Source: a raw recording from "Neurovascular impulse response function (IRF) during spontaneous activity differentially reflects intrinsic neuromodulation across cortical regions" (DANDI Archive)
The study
The authors use widefield imaging of dorsal cortex in awake, head-fixed mice to ask how spontaneous neuronal activity, haemodynamics and neuromodulator release relate, while pupil, whisking and body movement track arousal.

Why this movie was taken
It is one of many resting-state recordings, not chosen for any event. Female Thy1-jRGECO1a mouse, EEG electrodes, windows over both hemispheres, anterior up (picture may be rotated or mirrored). No stimulus or drug is stated. Left: population neuronal calcium (jRGECO1a). Middle: norepinephrine (GRAB-NE). Right: total haemoglobin (blood volume). Same field in each; brighter is above that pixel's clip median, darker below; black is outside exposed cortex. Ranges: calcium -6.8 to +9.1%, GRAB -3.0 to +3.3% dF/F, haemoglobin -2 to +2 uM. Excerpt of 54 s, 181 frames, 0.3 s apart; middle and right are sampled every 0.6 s with one frame interpolated between. Smoothed; single cells are not resolved. Fluorescence is haemoglobin-corrected, but vessel artefacts can remain; motion and bleaching are uncorrected. No scale. Pupil (% of eye diameter, recording median 24): about 48-55 in 0-8 s, falling to 25 by 22-24 s, 38 at 28-30 s, about 24-30 from 32 s, 38 at the end.

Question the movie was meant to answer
How do calcium, norepinephrine and blood volume vary over cortex and time at rest, and does their relation depend on arousal?

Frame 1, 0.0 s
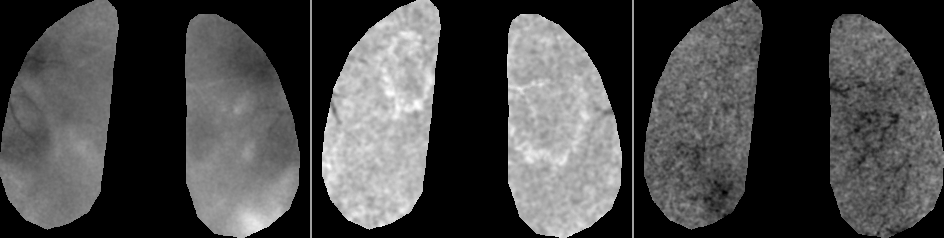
The dorsal cortex of this awake mouse is in a high-arousal state, with norepinephrine raised and blood volume low. Three linked systems are being read out. Thy1-jRGECO1a reports summed calcium, mostly from pyramidal neurons and their neuropil. GRAB-NE reports extracellular norepinephrine, which in cortex comes from widely branching locus coeruleus axons. Total haemoglobin reports how much blood the pial and parenchymal vessels hold. In other work, local activity dilates arterioles within a second or two, while norepinephrine can constrict them and also alters neuronal excitability, so blood volume need not simply follow calcium. The recording asks how this balance changes as arousal drifts without a stimulus.

Here the pupil is wide, about twice its recording median, and GRAB-NE sits above its median almost uniformly in both hemispheres, as expected of diffuse release. Haemoglobin is below median over most of both windows, which fits adrenergic constriction, though one frame cannot show cause. Calcium is regional instead: near median over much of cortex, lower in anterolateral patches, and highest at the posterior edge of one hemisphere, probably visual cortex. The thin branching lines follow vessels and probably reflect incomplete haemoglobin correction or motion, rather than local release or firing.

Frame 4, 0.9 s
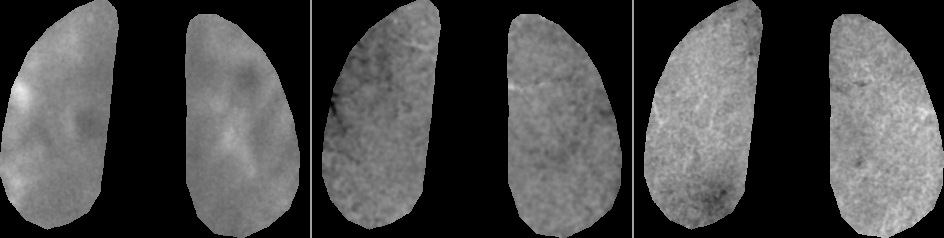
The cortex's norepinephrine and blood-volume signals swap sign within a second, while the pupil stays wide. GRAB-NE falls in both hemispheres from well above its median to near or below it, lowest anterolaterally in one hemisphere. Haemoglobin rises above median over most of both windows, mainly in the first 0.6 s, though a posteromedial patch in one hemisphere stays low.

This opposition fits vessels refilling as adrenergic constriction eases, but such simultaneity is suspicious: constriction should take time to relax, and GRAB sensors release norepinephrine over a second or so. More blood also absorbs fluorescence, so incomplete correction, or brain motion, may exaggerate the GRAB fall; vessel lines switching contrast support that caution.

Calcium moves separately. The posterior focus fades by 0.6 s, while activity brightens along the opposite hemisphere's lateral edge, first anterolaterally, then further back, probably in lateral sensorimotor cortex. A central patch also strengthens in the first hemisphere. Pyramidal populations are thus active in changing regional patterns, not following the broad GRAB-NE fall.

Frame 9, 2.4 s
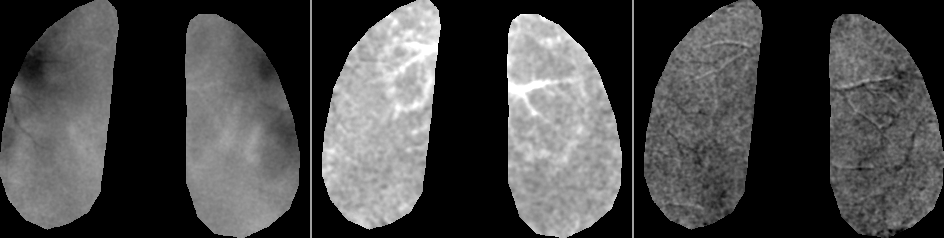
The cortex swings back to high norepinephrine and low blood volume, after a brief spread of calcium activity. GRAB-NE dips further at 1.2 s, recovers by 1.8 s, then climbs well above median across both hemispheres by 2.4 s. Haemoglobin falls over the same steps to below median. The pupil stays wide, so a burst of locus coeruleus release with adrenergic constriction is plausible.

However, blood volume falls without a visible delay, and the full reversal within about 2 s weakens my refilling explanation. The GRAB-NE rise is strongest along branching vessels, so brain motion or residual blood absorption probably inflates it.

Pyramidal populations are active first: anterior cortex brightens in both hemispheres by 1.2–1.5 s, then lateral patches, roughly mirrored by 2.1 s, as expected of callosally or subcortically coupled areas. These fade by 2.4 s, leaving anterolateral areas low. The order fits neuronal activation preceding norepinephrine release, but one episode cannot establish cause.

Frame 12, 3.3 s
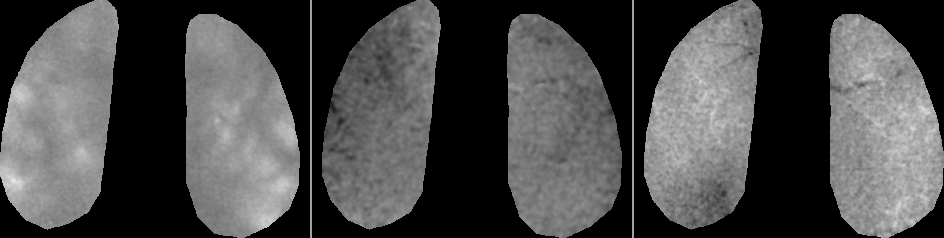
The cortex reverses again, to low GRAB-NE and high blood volume, while pyramidal activity reorganises on its own course. GRAB-NE drops from well above median to about median by 3.0 s in both hemispheres, largely within one sampling step, and slips below it by 3.3 s, lowest anterolaterally in one. Haemoglobin rises over the same step, except in that hemisphere's posteromedial patch, which has stayed low through both swings.

This second cycle, about 2.4 s after the first, makes my burst-and-constriction account less likely: release, clearance, sensor unbinding and vessel relaxation should lag one another. Body movement, or breathing or pulse aliased by 0.6 s sampling, probably contributes; vessel lines flip contrast again. Residual blood absorption may add to it, although in a control clip from another mouse, carrying a norepinephrine-insensitive sensor, fluorescence follows blood volume only weakly. A real norepinephrine component remains possible.

Calcium recovers in the dark anterolateral areas, first along one hemisphere's lateral edge by 2.7-3.0 s. By 3.3 s, lateral and posterior patches are active in both hemispheres, roughly mirrored, suggesting coupled sensory networks in an aroused cortex.

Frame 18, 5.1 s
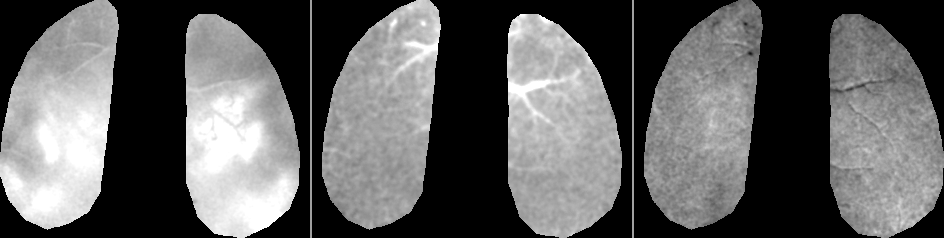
Pyramidal populations in both hemispheres fire together in the largest calcium event so far. Calcium has been raised broadly since 3.3 s, with central patches at 3.6-3.9 s, mainly in one hemisphere first, and there again at 4.8 s. Within one 0.3 s step it then jumps across central and posterior cortex by 5.1 s, probably somatosensory, parietal and visual areas, while anterior cortex rises much less. The regional pattern is absent from the other signals, so blood absorption cannot easily explain it. Shared callosal or thalamic drive is likely, perhaps with movement, since body movement has roughly doubled since the start.

GRAB-NE is lowest at 3.6 s, then climbs in both hemispheres to 4.8 s. Haemoglobin falls only until 4.2 s, then levels off slightly above median, so GRAB-NE keeps rising after blood has stopped draining and absorption alone fits poorly. Large anterior vessels brighten most in GRAB-NE, keeping motion suspect. GRAB-NE climbs before the calcium peak but after calcium's broad rise began, so the order cannot say whether activation leads release. At 5.1 s it is too early to expect functional hyperaemia from the main burst.

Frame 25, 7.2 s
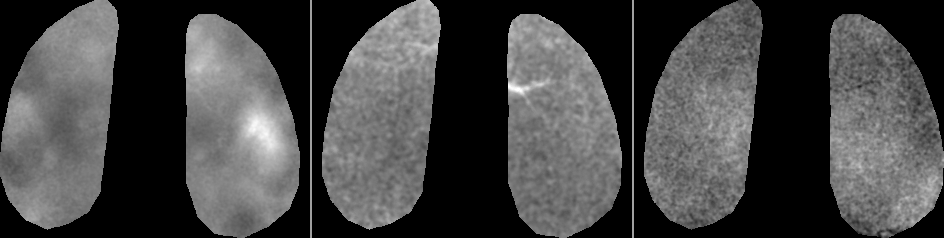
The synchronous pyramidal burst breaks up, and blood volume then rises in a pattern partly consistent with functional hyperaemia. Calcium falls widely within 0.3 s, yet posterolateral patches in both hemispheres and one hemisphere's central patch last to 6.6 s. Such uneven persistence suggests continued local firing rather than indicator decay alone. By 7.2 s central cortex is low, and a new lateral focus, probably sensory cortex, is active mainly in one hemisphere, so the shared drive has given way to more local activity.

Haemoglobin jumps in both hemispheres between 5.4 and 6.0 s, about a second after the burst, then drains first from anterior cortex, staying higher in central and posterior areas that had fired. However, one posterior pole fired strongly yet gains little blood, and GRAB-NE dips as vessels flip contrast, so the recurring 2.4-s swing probably contributes. From 6.6 to 7.2 s haemoglobin falls without a clear GRAB-NE rise, so the two are not strict mirror images, and one shared artefact cannot explain everything.

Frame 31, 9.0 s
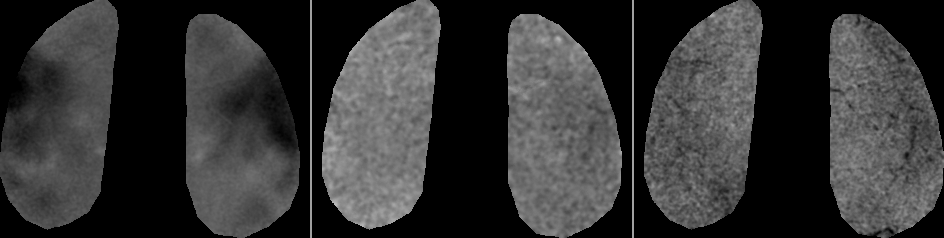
Lateral pyramidal populations in both hemispheres fire together briefly, then fall unusually quiet. The single-hemisphere focus gives way at 7.5 s to a roughly mirrored lateral burst, probably in sensorimotor cortex. By 7.8 s only patches remain, and by 8.1-8.4 s the lateral areas that had fired are below median. Anterolateral calcium stays low to 9.0 s, while medial cortex is less affected. This suggests withdrawn shared drive or active inhibition, perhaps after a movement. Haemoglobin shows no matching lateral rise, so blood absorption alone is unlikely to explain the trough.

GRAB-NE rises across both hemispheres by 7.8 s, stays high at 8.4 s and eases by 9.0 s. Norepinephrine could contribute to the quieting, but vessels turn dark in both fluorescence signals, keeping movement suspect. Haemoglobin evens out toward median by 8.4 s, then falls, with no strong hyperaemia after the burst. GRAB-NE therefore rises without the blood loss seen in earlier swings, further weakening any fixed inverse relation. The pupil is only beginning to constrict.

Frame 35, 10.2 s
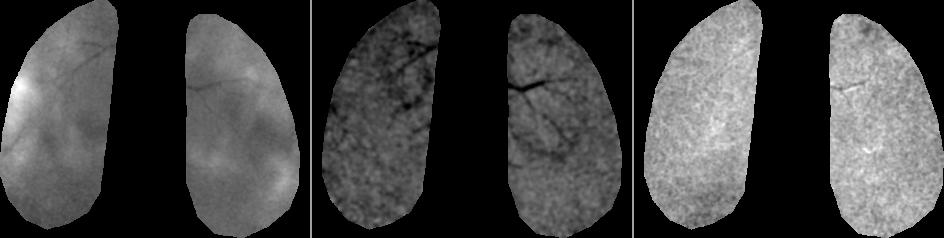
Pyramidal populations recover from the lateral trough along a medial-to-lateral sequence. Calcium is still low anterolaterally at 9.3 s, as a central patch appears in one hemisphere. Roughly mirrored central patches follow at 9.6 s, then lateral ones at 9.9 s. By 10.2 s one hemisphere's lateral edge dominates, with weaker activity in the other. This suggests returning bilateral drive, perhaps across somatosensory areas, that becomes asymmetric; a lateral rebound from inhibition is possible.

GRAB-NE rises in both hemispheres by 9.6 s, then falls well below median by 10.2 s as haemoglobin rises. The inverse swing has returned. The filling reaches anterior cortex that showed little calcium activity, so local hyperaemia alone is a poor explanation. Large vessels running toward the midline, probably draining veins, stay dark while surrounding GRAB-NE reverses. Sustained displacement or altered vessel filling could mark these lines, but the diffuse swing needs a further cause: residual absorption, another movement or real norepinephrine decline.

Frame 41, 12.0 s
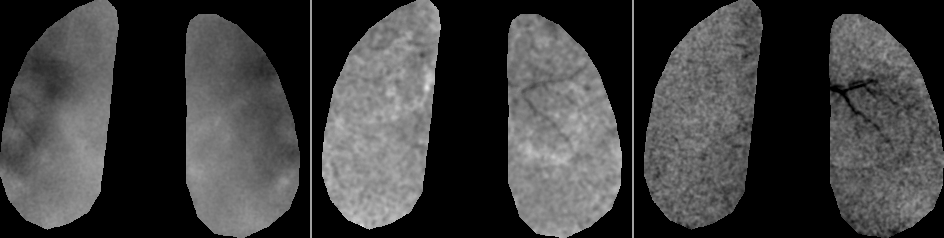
Frontal and anterolateral pyramidal populations in both hemispheres fire together in a brief, strong burst, then fall quiet. The lateral activity fades by 10.5 s, an anterolateral focus appears in one hemisphere at 10.8 s, and mirrored anterior cortex, probably motor areas, lights up at 11.1 s. By 11.4 s it is below median, and anterolateral troughs persist to 12.0 s. This repeats the burst-then-trough pattern near 7.5 s, suggesting shared motor or arousal drive followed by inhibition. The indicator can follow such a drop, since jRGECO1a in Thy1 mice has a half-decay of about 0.15 s in other work (PMC6181368), so firing probably stopped abruptly.

Blood volume peaks at 10.8 s, before the burst, then falls throughout with no anterior hyperaemia yet. In one hemisphere, lateral cortex loses blood by 11.4 s, before the large medial vessels darken by 12.0 s, consistent with drainage from tissue toward pial veins. GRAB-NE climbs above median meanwhile, so added norepinephrine-driven constriction is possible. The ring-like outlines that are dark in GRAB-NE at 10.8 s hold no extra blood, and the same outlines were bright when GRAB-NE was high, so they probably mark uneven sensor expression or a fixed feature of the preparation rather than vessels.

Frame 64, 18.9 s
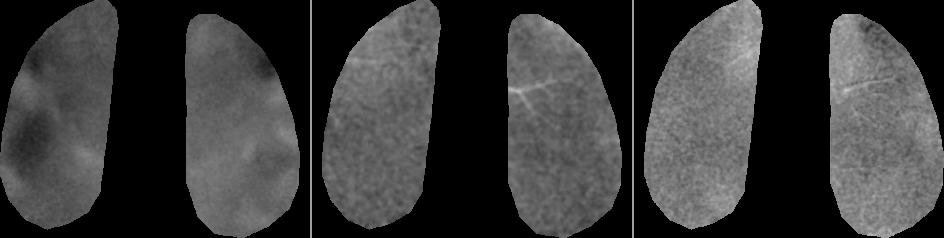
Pyramidal populations across anterolateral cortex fall nearly silent together, then rebound, as the constricting pupil reports falling arousal. Two mirrored lateral bursts come first, at 13.8 and 14.7 s, and one hemisphere's lateral focus outlasts the second. Calcium then reaches its deepest trough so far by 15.6 s: anterior and lateral cortex drop in both hemispheres, much more broadly in one, while posteromedial cortex is spared. Low haemoglobin then argues against blood absorption, though movement could contribute. Lateral cortex rebounds by 15.9 s, most strongly in one hemisphere, and is roughly mirrored by 16.5 s; by 17.7 s activity lies further back. This resembles a down-state and rebound, which become commoner at low arousal in other work. Strong lateral foci then appear in one hemisphere at 18.0 s and in the other at 18.6 s, but by 18.9 s these have faded, leaving a lateral trough in the first.

GRAB-NE is high at 15.6-16.5 s and falls below median by 17.4 s as haemoglobin peaks, yet stays low at 18.9 s although blood has returned to median. Falling norepinephrine with relaxing vessels is plausible for the first step, perhaps with hyperaemia after the rebound, although filling reaches weakly active anteromedial cortex. One large vessel is bright in GRAB-NE at 16.5 s while dark in haemoglobin, and still bright after its blood signal has recovered, so residual absorption alone cannot explain it.

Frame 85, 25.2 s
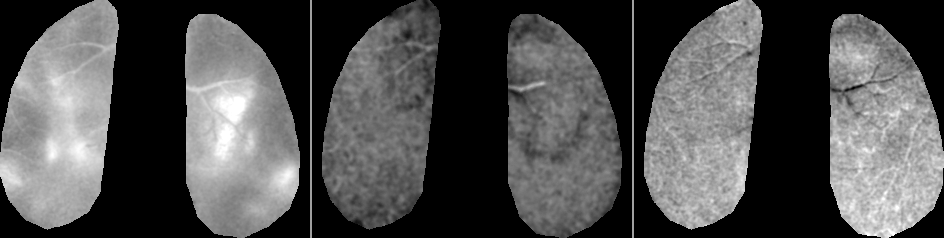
Pyramidal populations leave a quiet, low-arousal phase and fire in a sequence that recruits much of both hemispheres. Calcium is mostly low to 21.6 s, when central cortex is deeply suppressed, but anterior and lateral cortex of both hemispheres fires in one strong, brief burst at 21.9 s and is quiet again by 22.2 s, as the pupil nears its minimum. By 23.1 s mirrored anterolateral cortex fires strongly; by 24.0 s those areas are low and activity lies further back. At 25.2 s calcium is high almost everywhere, strongest in central and posterolateral patches. This suggests low-arousal bursts, then an arousal or movement onset, since body movement and whisking average higher after 24 s. Vessel lines appear in calcium at 25.2 s, so motion may inflate the diffuse rise, but hardly the mirrored patches.

Medial cortex loses blood from 21.6 s and is lowest at 24.0 s, without a matching GRAB-NE pattern. Its calcium was among the lowest at 21.6 s, so reduced local activity could explain the loss. GRAB-NE rises modestly by 24.0 s, then falls by 24.6-25.2 s, so it shows no surge with the broad activation. Haemoglobin jumps by 24.6 s instead, plausibly hyperaemia after the 23.1-24.0 s activity, although the recurring inverse swing could contribute.

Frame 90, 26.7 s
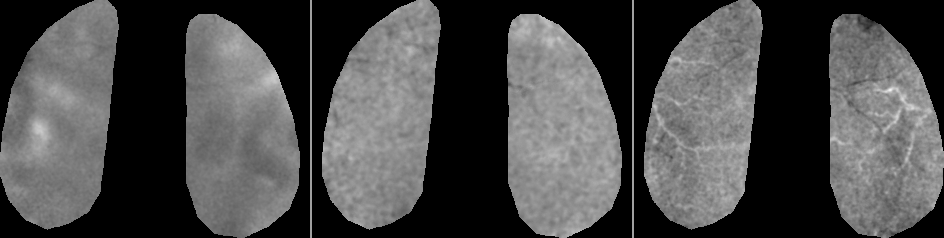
Pyramidal populations sustain the broad activation, fire together once more, then disengage as the arteries supplying lateral cortex fill. Calcium eases by 25.8 s, then surges at 26.1 s in central and posterior cortex of both hemispheres, while anterior cortex stays lower. By 26.7 s most of this has collapsed, leaving a lateral focus in one hemisphere and a weak lateral edge in the other, so shared drive again gives way to local activity.

Diffuse haemoglobin falls sharply by 25.8 s and partly recovers by 26.4 s, but tortuous, branching lateral vessels, probably pial arteries, stand out increasingly and remain bright to 26.7 s. This fits arterial dilation about a second after the broad activation, before surrounding tissue refills.

GRAB-NE jumps by 25.8 s and stays modestly raised, compatible with renewed arousal. However, large medial vessels flip oppositely in GRAB-NE and haemoglobin by 26.4 s, suggesting movement or residual absorption there; the lateral arteries show no such matching flip.

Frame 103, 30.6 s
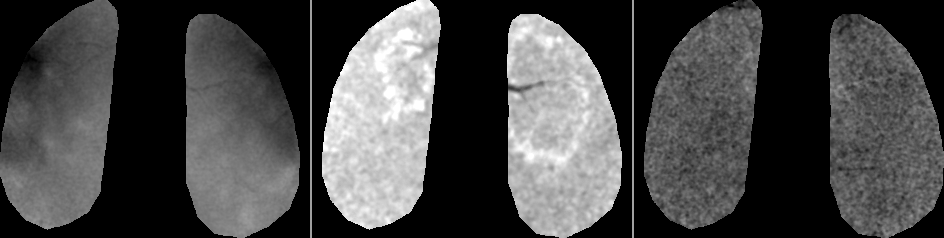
The cortex drains its hyperaemic blood, then enters a state of high GRAB-NE and low blood volume while anterolateral pyramidal populations fall quiet. Tissue haemoglobin rises by 27.3 s while lateral arteries stay filled and large medial vessels are low. Those vessels refill by 28.2 s, and one hemisphere's still stands out at 29.4 s after its arteries fade. This is compatible with arterial inflow followed by venous drainage, although the same vessels flipped briefly near 26.4 s, as displacement could make them do.

Calcium rises again centrally in both hemispheres at 27.0 s, followed by a posterolateral burst in one at 27.3 s. By 30.0 s, anterolateral cortex is low in both hemispheres while central and posterolateral patches fire; at 30.6 s the trough persists. The moderately wide pupil makes a purely low-arousal down-state less likely than I suggested at 18.9 s.

GRAB-NE dips at 27.6 s, recovers by 28.8 s and climbs steeply after 29.4 s. Haemoglobin is already low by 28.8 s and falls only a further 0.25-0.45 uM while GRAB-NE gains about 1.7%, so absorption alone explains the climb poorly; norepinephrine release is plausible. The bright rings in GRAB-NE, unmatched in calcium or haemoglobin, keep the same outlines in earlier bright and dark phases, so they probably mark uneven sensor expression or fixed optics rather than local release.

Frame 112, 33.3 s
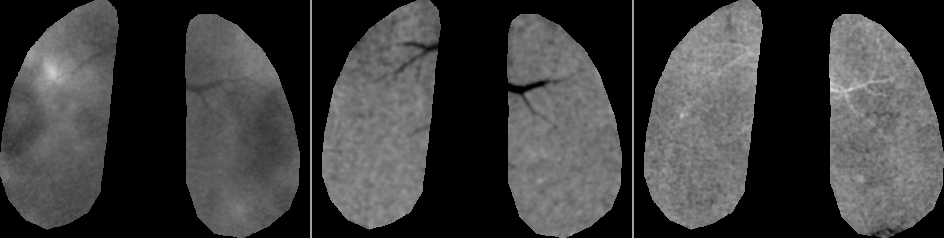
Pyramidal activity moves forward along lateral cortex as the pupil returns to near its low-arousal median. Calcium brightens in mirrored posterolateral patches at 31.2 s, then in lateral cortex, mainly of one hemisphere, by 31.8 s. By 32.4 s anterolateral cortex fires on both sides, with troughs behind it. Most cortex is low by 33.0 s, before a focal anterior rebound in one hemisphere. The order roughly reverses the front-to-back sequence at 23-25 s, suggesting a travelling low-arousal wave or successive recruitment of sensory and motor areas, each then suppressed.

GRAB-NE loses most of its high signal by 31.2 s and is near median by 31.8 s, rises again at 32.4 s and is back at median by 33.0 s, while haemoglobin moves oppositely. Losing so much within one 0.6 s step looks fast for norepinephrine clearance and sensor unbinding, so release was probably only part of the surge at 30.6 s. Medial vessels flip oppositely in both signals, favouring movement or residual absorption. They fill most clearly in the hemisphere with the weaker burst, so local hyperaemia alone fits poorly.

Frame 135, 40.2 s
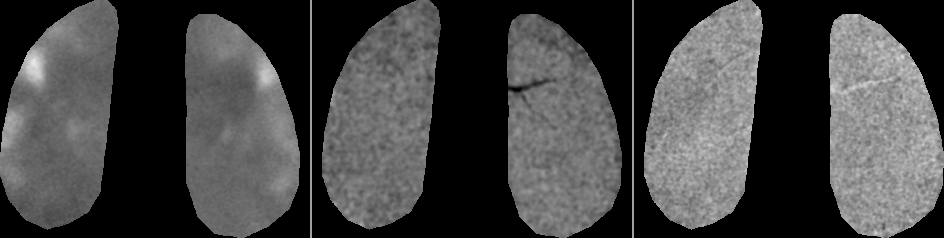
Pyramidal populations alternate between anterolateral silence and lateral firing, while blood refills the tissue and then, briefly, the large medial vessels. With the pupil near its low-arousal median, calcium falls deeply along anterolateral cortex in both hemispheres by 34.5 s, rebounds strongly in one at 34.8 s and more weakly in both by 35.7 s, then fades. At 37.2 s the hemispheres diverge, lateral cortex being low in one and active in the other; a lateral burst joins both at 37.5 s, and by 37.8 s one is low again while the other still fires centrally. Anterolateral cortex is silent in both at 38.4 s. By 40.2 s mirrored anterolateral foci dominate, probably sensorimotor cortex recruited by shared callosal or thalamic drive.

Tissue haemoglobin rises by 35.7 s, with an anterolateral patch in one hemisphere, and the medial vessels fill most strongly at 36.6 s. This fits venous drainage after hyperaemia, but the peak is brief and displacement could mimic it. Those vessels become less dark in GRAB-NE as their blood peaks, so residual absorption explains them less well than I suggested at 33.3 s.

GRAB-NE is high at 34.5-35.4 s and drops well below median by 36.0 s as blood peaks, but by 37.8 s both are low in one hemisphere's central cortex. The inverse relation is therefore not fixed, even at low arousal.

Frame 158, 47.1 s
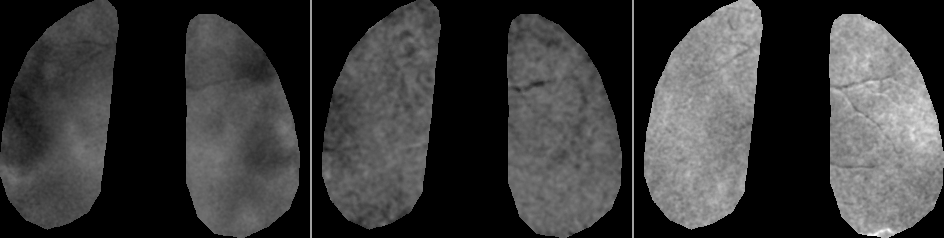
Pyramidal populations in lateral cortex of both hemispheres fire in strong mirrored bursts, then fall silent as blood volume rises. The foci seen at 40.2 s give way to an anterolateral trough by 41.4 s and a brief mirrored lateral burst at 42.3 s. Activity returns further back by 43.8 s, and another trough at 44.4-45.0 s precedes the strongest burst, probably somatosensory, at 45.9-46.2 s. By 46.5 s anterior and lateral calcium has plunged on both sides; after a partial rebound much of the same lateral cortex is low again at 47.1 s. This suggests synchronous excitation followed by inhibition or lost drive at low arousal.

In one hemisphere, lateral cortex that had just fired holds more blood than central cortex by 46.2-46.8 s, suggesting local functional hyperaemia, but by 47.1 s most of both hemispheres is filling too, so only part of the response is local. The other hemisphere fills more evenly despite a comparable burst and a deeper trough, so absorption alone cannot explain the silence.

GRAB-NE is high at 41.4 s with low blood volume, low at 43.8 s with high, and below median during the strongest burst, so firing this strong needs no norepinephrine surge. Vessels carry paired bright and dark edges in haemoglobin, indicating displacement.

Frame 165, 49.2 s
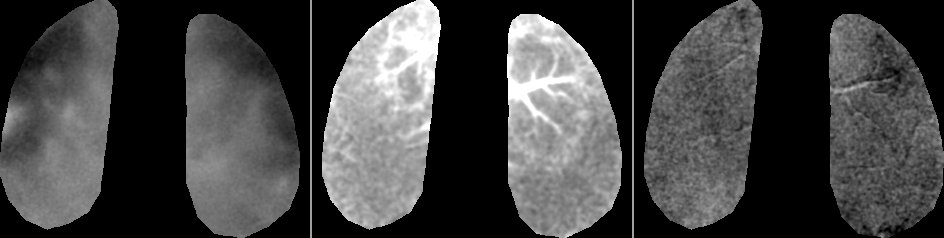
Tissue blood volume collapses before GRAB-NE surges, so constriction driven by that surge cannot easily explain the loss. GRAB-NE drops well below median by 47.4 s while haemoglobin stays high. Between 48.0 and 48.6 s blood falls by about 1 uM in both hemispheres, lowest anterolaterally in the one that had filled laterally, with posterior cortex draining later in the other. GRAB-NE's steepest rise follows by 49.2 s, with only about a third as much further blood loss, so simple residual absorption also fits poorly. Release with renewed arousal is possible, but the brightest large vessels and the paired vessel edges in haemoglobin implicate movement. The lateral filling seen at 47.1 s drains together with the rest of the cortex, so it was not a lasting local response.

Pyramidal populations recover patchily by 48.0 s and more widely by 48.6 s, strongest laterally in one hemisphere. Roughly mirrored troughs appear at 48.9 s, then lie along anterolateral cortex by 49.2 s beside one surviving lateral focus. Calcium therefore repeats burst-then-silence before GRAB-NE peaks, favouring inhibition or lost drive over norepinephrine as its trigger.

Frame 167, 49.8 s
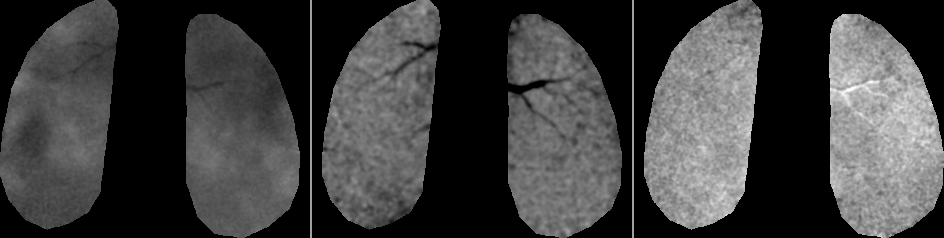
The cortex loses its high GRAB-NE signal and refills with blood within one 0.6-s sampling step, too fast for norepinephrine clearance and sensor unbinding to explain comfortably. GRAB-NE falls by about 2% to slightly below median in both hemispheres as haemoglobin rises above it, so movement or residual absorption probably drove much of the preceding surge. However, in a control clip from another mouse with a norepinephrine-insensitive sensor no step exceeds about 1.3%, so some norepinephrine component cannot be dismissed. Large medial vessels flip from bright to dark in GRAB-NE and turn dark in calcium. Only one hemisphere's vessels stand out as filled in haemoglobin, so absorption alone cannot explain both sides. Lateral filling is strongest in the hemisphere that lacked the bright surviving focus, which also fits poorly with purely local hyperaemia.

Pyramidal populations stay suppressed. Lateral troughs deepen and spread back by 49.5 s, while small, roughly mirrored anterolateral foci appear and then fade. The troughs ease by 49.8 s, but calcium remains low broadly, suggesting drive has not fully returned.

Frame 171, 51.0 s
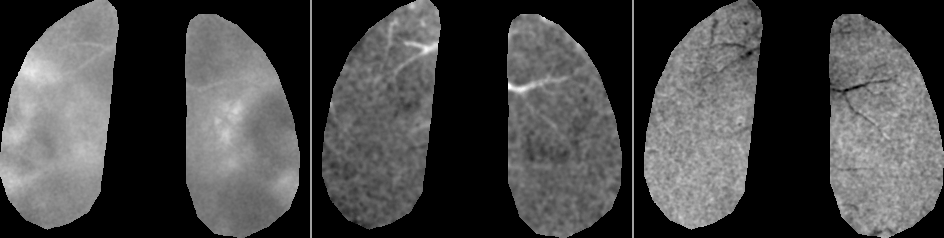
Pyramidal populations escape the quiet phase as drive returns broadly, then becomes regional. Calcium rises across both hemispheres by 50.1 s, led by an anterolateral focus in one. A strong patch then builds in the other's central cortex, probably somatosensory or parietal, peaking at 50.7 s and partly fading by 51.0 s as the first hemisphere's anterolateral cortex fires again. Lateral cortex beside the central patch stays suppressed, so recovery is not uniform; local inhibition or missing thalamic input could hold it down. Body movement and whisking average higher after 50 s, so movement may supply the returning drive.

GRAB-NE falls clearly below median by 50.4 s while tissue haemoglobin also declines toward median. Residual absorption should brighten GRAB-NE as blood drains, so it cannot explain this step; some genuine norepinephrine clearance is possible. Medial vessels, however, turn bright in GRAB-NE and dark in haemoglobin, with paired edges, so absorption or movement still dominates there. The central patch shows no local hyperaemia yet, but it is too recent to exclude one.

